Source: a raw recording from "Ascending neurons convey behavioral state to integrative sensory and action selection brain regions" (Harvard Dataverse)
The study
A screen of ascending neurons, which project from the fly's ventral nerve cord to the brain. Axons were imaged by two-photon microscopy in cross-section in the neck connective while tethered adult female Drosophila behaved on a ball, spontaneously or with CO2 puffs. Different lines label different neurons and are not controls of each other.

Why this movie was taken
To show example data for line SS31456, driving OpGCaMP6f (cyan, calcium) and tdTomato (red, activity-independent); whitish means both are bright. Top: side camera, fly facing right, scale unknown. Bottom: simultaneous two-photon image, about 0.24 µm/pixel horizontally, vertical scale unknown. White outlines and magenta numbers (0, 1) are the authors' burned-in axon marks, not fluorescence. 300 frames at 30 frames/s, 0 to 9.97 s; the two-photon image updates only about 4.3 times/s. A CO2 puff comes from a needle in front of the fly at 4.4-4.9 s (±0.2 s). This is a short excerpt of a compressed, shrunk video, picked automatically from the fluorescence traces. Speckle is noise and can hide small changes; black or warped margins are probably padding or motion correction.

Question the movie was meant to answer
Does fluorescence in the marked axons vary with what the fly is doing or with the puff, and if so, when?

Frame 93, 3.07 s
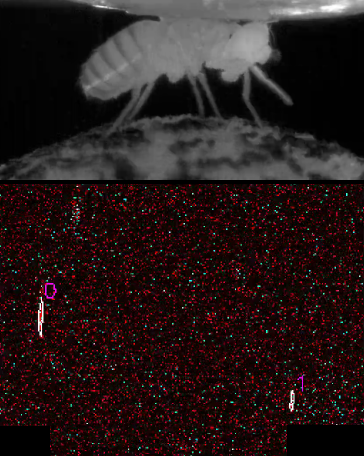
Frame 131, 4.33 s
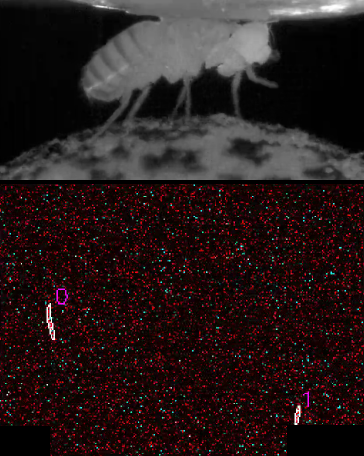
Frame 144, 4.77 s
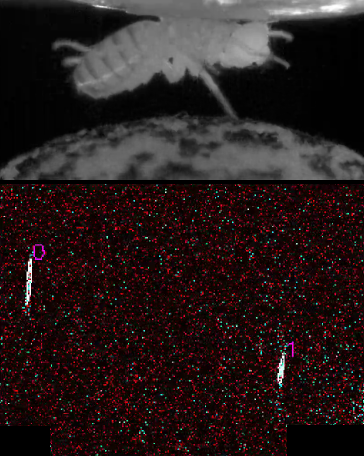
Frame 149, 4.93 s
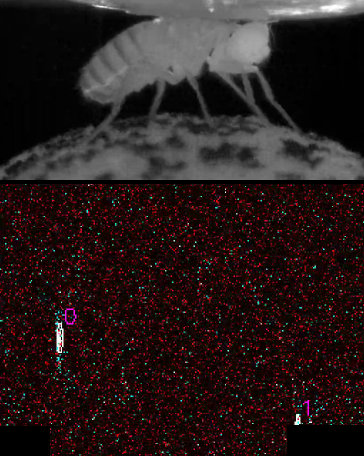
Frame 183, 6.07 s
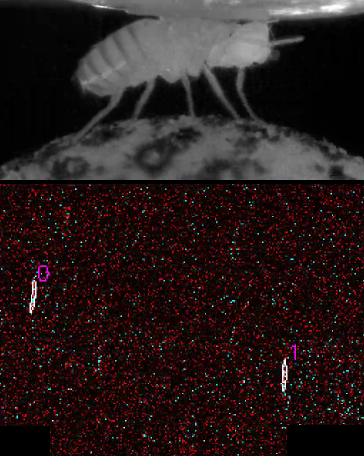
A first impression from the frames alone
The puff-time 'struggle' may be an attempted take-off followed by a flight-like leg posture. Frames: within one camera frame at 4.47 s both forelegs go forward to head level and both hindlegs go back beside the abdomen, while a middle leg stays as the last prop. The posture is largely held, with no leg on the ball at 4.60 s and again at 4.74 s, and legs still held up at 4.77 s. Established knowledge: fly take-off is powered mainly by the middle legs, and loss of foot contact promotes flight. Inference: this looks more ordered than flailing, so the axon calcium could relate to a take-off or flight state. No wings can be seen to confirm it.

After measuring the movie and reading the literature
Tethered fly kicks off ball during CO2 puff
Once, at about the time of a single CO2 puff, a tethered fly swung its front and hind legs off the ball within about one video frame and moved them about for a third of a second; this looks more like a startle or struggle than take-off followed by a held flight posture, though the video cannot prove which.

What cannot be settled comes first. This is one event, in one fly, at one puff. Whether the puff caused it, and whether its first stroke is a jump, would need repeated and air-only puffs, high-speed video and muscle recordings; none is available.

What is seen is abrupt. At frame 134 one foreleg and one middle leg are raised. One 33 ms frame later both forelegs are at the head and both hindlegs beside the abdomen, with one visible middle leg on the ball. No hindleg pixel appears behind the fly in the 134 frames before; three frames on there are about 600. In 3 of the next 10 frames no leg is seen on the ball, and the legs are back by frames 145-146. The frames are all distinct, so the excerpting and compression did not create the movement. They could hide its details: 30 fps blurs the stroke order, only one camera view is given, and the puff time is known only to 0.2 s, so onset could even slightly precede it.

The claim that the posture is largely held fails in its strict form. Hindleg masks overlap by 0.01-0.46 in 10 of 10 frame pairs, against 0.79-1.00 when standing still. Moving legs in walking also score low and one positive control failed, so this excludes only a rigid pose. By eye the hindlegs splay, drop and rise, and a middle leg lands and lifts.

Startle or struggle is the best reading, about 70%. DeepFly3D mentions tethered flies that struggle by pushing forelimbs against the stage, and kicking and puff-evoked responses are described in other tethered flies. A flight posture is unlikely: the protocol followed removes indirect flight muscles, although not verified in this fly and not excluding a central command. Normal take-off is wing raising, middle-leg jump, wing depression. The orderly first frame and a slightly raised thorax signal keep an aborted jump at about 18%.

The axons do not decide. Outlines look whiter afterwards, but two measures of axon 0 disagree, and axon 1 is equally high later without the posture. Puff, movement and tissue shift coincide.

It repeats in 0 of 4 other movies. The only one with a puff shows a single hindleg kick about 0.4 s before its nominal puff and then a planted stance, which counts mildly against a general puff response. These are other lines.

The paper's behaviour classes include no struggle, jump or flight, and those words for struggling do not occur. The traces are probably in Supplementary Video 2. I judge this an ordinary kind of tethered-fly response, seen once.

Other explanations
1. Escape-jump or take-off command without flight, about 18%. For: very fast onset, fore- and hindlegs released together, a middle leg last on the ball, abrupt ball-pattern shift at 134-136 (noisy, walking gives similar values), slightly raised thorax-patch change. Against: only one middle leg is seen extended, one middle leg was already lifted at 134, and middle legs keep lifting and re-touching. The power stroke is too fast for 30 fps (established knowledge); wings are not visible.
2. Sustained flight-like leg posture after loss of contact, about 5%. Against: 0.33 s only, not rigidly held, footing regained repeatedly. The dissection protocol the study follows 'with minor changes' removes indirect flight muscles 'at the expense of flight-related behaviors'. This was not checked in this fly, and it removes flight output, not a central flight state.
3. Grooming or ball pushing, classes in the paper, about 5%. Against: forelegs and hindlegs airborne at once, no rubbing seen.
4. Passive displacement by the jet, or a video artefact, about 2%. Against: legs move in opposite directions, some against the jet; ten distinct frames.
Axon calcium: by eye both outlines look whiter after onset (frames 143-153). Measured: near-axon cyan for axon 0 was 21.5 at frame 146 against 8-14 before, but a second ring measure gave only +0.3 SD. Axon 1 was +3.3 SD at 139, -1.6 SD at 146, and +2.7 and +3.6 SD at 160 and 174, without the posture. Puff, movement and tissue shift coincide, so a flight-state reading of the calcium is untested.

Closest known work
Nearest: PMC6828327 (DeepFly3D; opened, passages): similar rig; excludes flies that 'struggled', pushing forelimbs onto the stage. Same kind of behaviour; differs in being optogenetic and not described further. Left as new here: only the timing and leg-by-leg order of one such event near a puff. 
PMC4393157 (opened, passages): air puff to a tethered fly, stimulus-induced leg movements, kicking as a category; differs in recording dopaminergic descending neurons. 
PMC4525104 (opened, passages): normal take-off is wing raising, middle-leg jump, then wing depression; reference for the take-off reading, but in decapitated, thermogenetically activated flies. 
PMC3459902 (opened, passages): an air puff starts tethered flight recorded from flight muscle; so a puff can trigger flight in tethered flies with flight muscles, but no leg posture in the passages read. 
PMC6197219 (opened, passages): the dissection; removes indirect flight muscles, wings clipped in some cases. 
PMC9605690 (opened, passages): its ascending-neuron recordings used CO2 puffs of 0.5 or 2 s spaced 40 s apart; no struggle or escape description in the passages returned.

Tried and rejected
Repeated frames: rejected. Ball rotation by phase correlation and ball-edge height, to look for a jump thrust: uninformative, walking gives shifts of the same size. Thorax-patch frame difference as a proxy for thorax vibration: 2.5-7.2 over frames 135-144, against a walking median of 2.1 and a whole-movie 95th percentile of 5.4. This goes mildly against the view that nothing thoracic happened, but body movement explains it equally and 30 fps cannot resolve a wingbeat. Foreleg extension as a positive control for a held posture: failed (0.22-0.60), so the still period was used. Interior-of-outline cyan: few pixels, contaminated by outlines. Searches found no paper describing this posture on a ball.

